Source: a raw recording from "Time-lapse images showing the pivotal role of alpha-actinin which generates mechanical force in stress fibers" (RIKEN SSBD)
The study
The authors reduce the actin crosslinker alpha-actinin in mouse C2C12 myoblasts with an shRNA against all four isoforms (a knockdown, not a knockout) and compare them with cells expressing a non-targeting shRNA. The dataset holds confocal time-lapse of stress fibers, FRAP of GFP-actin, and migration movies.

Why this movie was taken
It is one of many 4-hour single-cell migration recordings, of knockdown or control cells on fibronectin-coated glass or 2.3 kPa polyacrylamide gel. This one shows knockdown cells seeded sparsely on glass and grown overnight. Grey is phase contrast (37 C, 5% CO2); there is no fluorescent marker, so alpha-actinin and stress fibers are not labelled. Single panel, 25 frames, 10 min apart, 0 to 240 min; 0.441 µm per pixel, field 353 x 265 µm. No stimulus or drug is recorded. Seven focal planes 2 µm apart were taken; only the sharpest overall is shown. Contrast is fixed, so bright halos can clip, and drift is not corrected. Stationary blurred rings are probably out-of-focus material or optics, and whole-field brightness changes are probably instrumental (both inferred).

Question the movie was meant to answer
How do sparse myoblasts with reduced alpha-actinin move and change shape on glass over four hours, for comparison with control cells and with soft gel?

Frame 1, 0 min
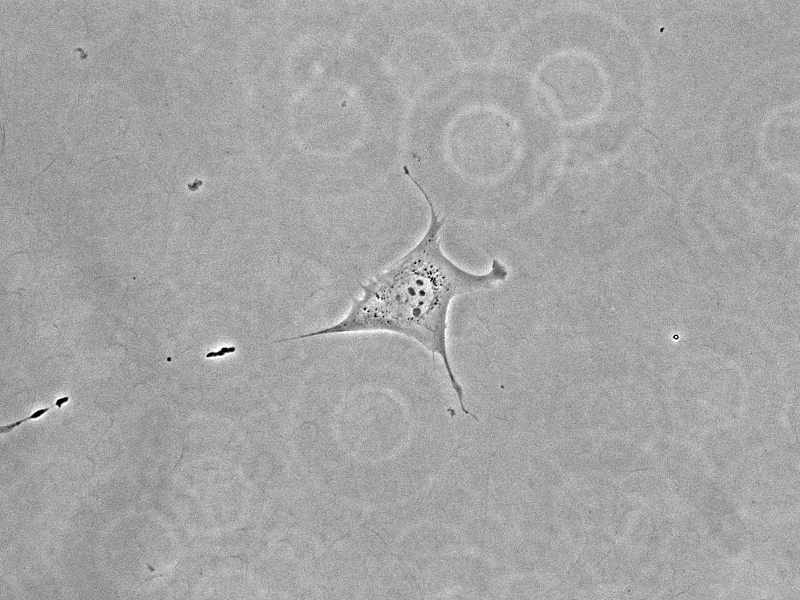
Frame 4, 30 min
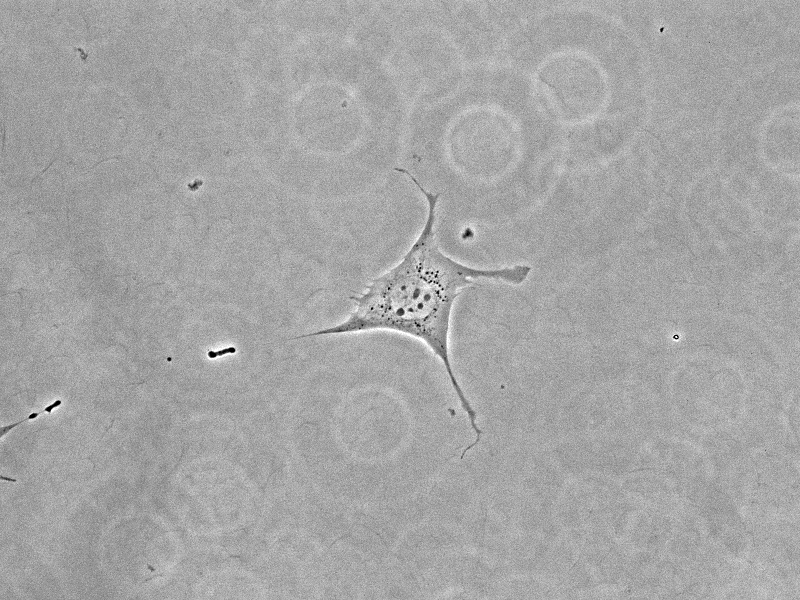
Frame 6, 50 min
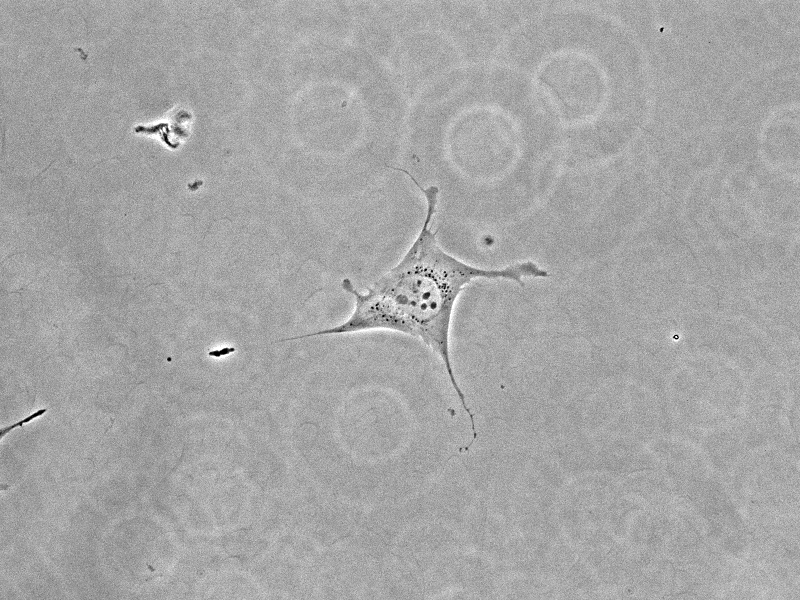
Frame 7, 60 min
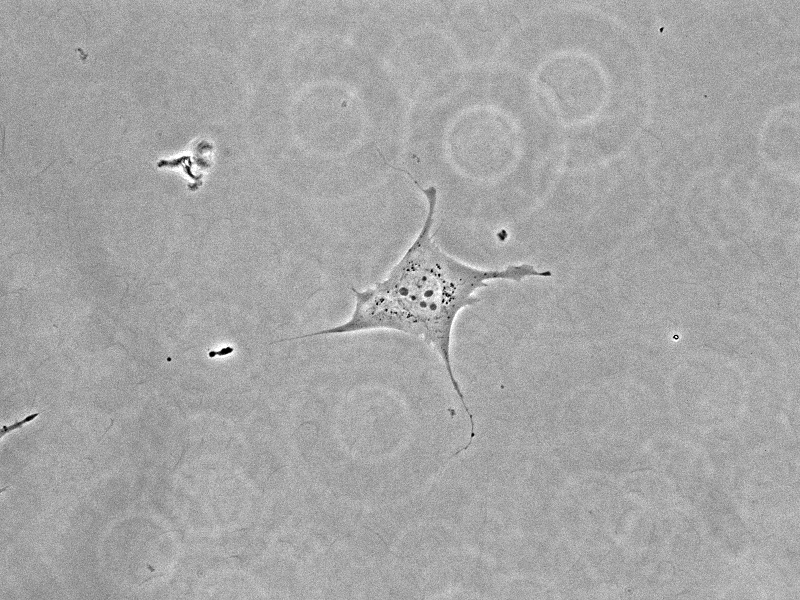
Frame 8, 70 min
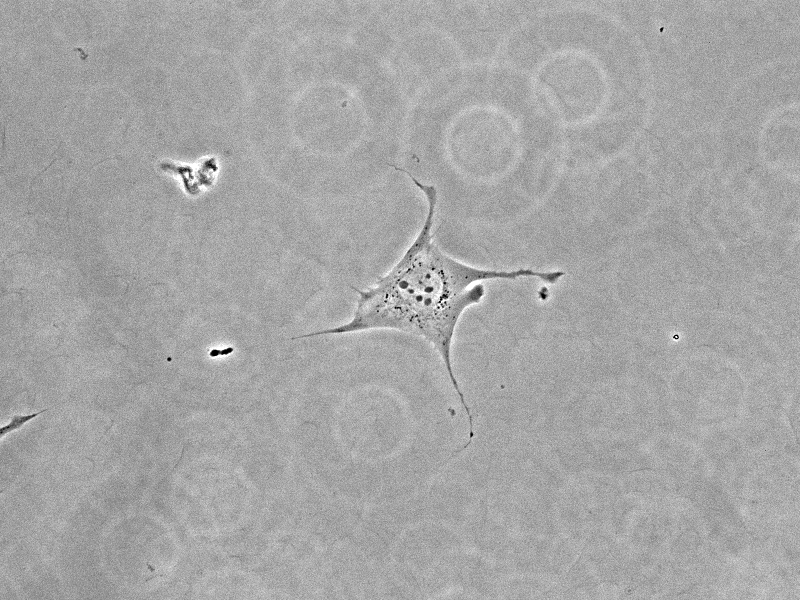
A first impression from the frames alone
The granule cluster appears to orbit the nucleus in the same direction as the nuclear rotation. Seen: the densest granule group lies between the nucleus and the upper and fan-tipped arms at 0-40 min. It lies on the fan-arm side near 60 min, toward the lower arm at 90-110 min, and on the side between the lower and tapered arms at 120-140 min, which is a clockwise sweep. The nucleus turns clockwise over the same period and stalls near the end of the sweep. Inference: the perinuclear cytoplasm, perhaps with the centrosome and its microtubules, may swirl with the nucleus, instead of the nucleus slipping inside a static cytoplasm. The notes describe only the nucleus. Individual granules cannot be followed at 10-min sampling, so independent redistribution remains possible.

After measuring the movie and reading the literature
Granules shift, but not with the turning nucleus
In one muscle precursor cell the nucleus turned clockwise by almost 300 degrees in four hours, and a cloud of dark granules beside it shifted the same way once, but with different timing, so the two did not stay locked together.

Three tests that would settle this could not be run: following single granules (10 min between frames is too long), seeing the centrosome or microtubules (no marker), and checking the other focal planes. The test that could be run, granule density against nucleolar angle, came out against sustained co-rotation in two of three time segments of one cell.

The first reader saw the densest granules travel clockwise around a nucleus turning clockwise and suggested a shared swirl. The sweep is real in part. The nucleus turned 172 deg by 120 min, went back 25 deg by 150 min, then continued to 291 deg (292.5 deg automatically). The upper-right granule share fell from 0.61 to 0.18 by frame 13, and a ridge track gives about 115 deg, robust to centre errors.

The timing does not match. In the first 40 min the nucleus turned 78 deg and the cluster 5-15. From 40 to 80 min the cluster moved about 100 deg and the nucleus 49. Then the cluster stayed while the nucleus advanced and reversed. A left group never orbited. Aligning granule density by a fraction of nuclear rotation gave best fractions near zero in frames 1-6 and 16-25, where nucleoli, the positive control, gave about one.

Some measurements lean the other way. Over frames 1-13 a 60-min lag favours co-motion, the ring next to the nucleus gives intermediate values with wide intervals, and frames 6-12 are undecided. At 10-min lag the two models barely differ. So brief or partial coupling remains open.

Of five other movies, none clearly repeats it. One knockdown cell leans weakly toward co-rotation with poor registration, another toward static or opposite; a third has a uniform ring and divides; both controls lack a usable cluster. Nothing can be said about alpha-actinin.

Only one of seven focal planes is shown, the same throughout. Granules leaving that plane on one side and entering it on another could mimic part of the shift. A steady density could also hide granules streaming through it.

Inferred, not tested: the cell's transport and shape place the granules, and one group was redistributed as the nucleus moved upward. The nearest opened paper is PMC12387757, where Caco-2 nucleus and cytoplasm circulate clockwise together; what is left is a timing mismatch in a single myoblast. C2C12 organelles are already known to sit asymmetrically (PMC10942803). The source paper was not available; the record does not mention this.

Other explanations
1. Perinuclear cytoplasm swirls rigidly with the nucleus. For: same direction, net 115 v 172 deg by frame 13; 60-min lag favours k>=1; KD_0203_9 weakly. Against: wrong timing, k about 0 in 2 of 3 segments, left group static. Probability 0.08.
2. Intermittent coupling, perhaps with centrosome and microtubules, in 40-80 min. For: frames 6-12 allow k up to 2; inner-ring estimates are intermediate. Against: the granules outrun the nucleus then (about 100 v 49 deg); outer-ring granules in frames 6-12 favour k from -0.15 to 0. No centrosome marker. Probability 0.25.
3. Granules fill space left as the nucleus moves up about 16 px in frames 5-9 (hand ellipses). For: timing. Against: fixed origin still gives +120 deg; density v room to the edge mean r -0.05, with an unreliable edge detector. Probability 0.3 as contributor.
4. Single-plane selection: of 7 planes 2 um apart, one is shown, so granules moving in depth could leave one side and appear on another. The same plane is used throughout, so no processing step; other planes were unavailable, so this is untested. Probability 0.1.
5. Drift or centre error. Debris looks stationary (by eye); centre jitter changes little. Probability 0.03.

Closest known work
Nearest opened: PMC12387757 (passages): isolated Caco-2 nuclei rotate clockwise at about 50 deg/h with the cytoplasm circulating the same way, driven by dorsal concentric actomyosin. Same: clockwise rotation (here about 73 deg/h average). Differs: myoblast with arms, and the granule pattern does not keep step. Left as new: only that timing mismatch, in one cell.
PMC10942803 (passages): C2C12 lysosomes, mitochondria and Golgi lie to one side of the nucleus-centrosome axis on micropatterns. Same cell line and asymmetric organelles; differs: no co-rotation test in the passages read.
PMC11347286 (passages): alpha-actinin depletion softens stress fibres; nothing on rotation in the passages read.
PMC6432717 (abstract): chiral actin swirling in fibroblasts on islands.
From memory, untested: older reports of nuclear rotation in fibroblasts.

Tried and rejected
Tests the claim needs: (a) granule density v nucleolar angle, done, against co-rotation in 2 of 3 segments; (b) individual granule tracking, cannot be run at 10-min sampling; (c) centrosome or microtubule marker, absent; (d) other focal planes, not available; (e) matched control cells, no comparable cluster.
Tried: mean granule direction, too weak (R 0.03-0.37); per-step peaks, r 0.09 and -0.05 at 10 and 20 min but 0.52 at 30 min; frames 13-16, during reversal, gave best k -1.0 at 10 and 20 min but from 3 and 2 pairs, with k=0 nearly equal at 20 min (0.30 v 0.33); inner ring (<7 px) uninformative in frames 6-12 and weak in 16-25; thresholds 14, 20, 28 keep frames 1-6 near k=0 at 30-40 min lag; room to the cell edge did not explain density.

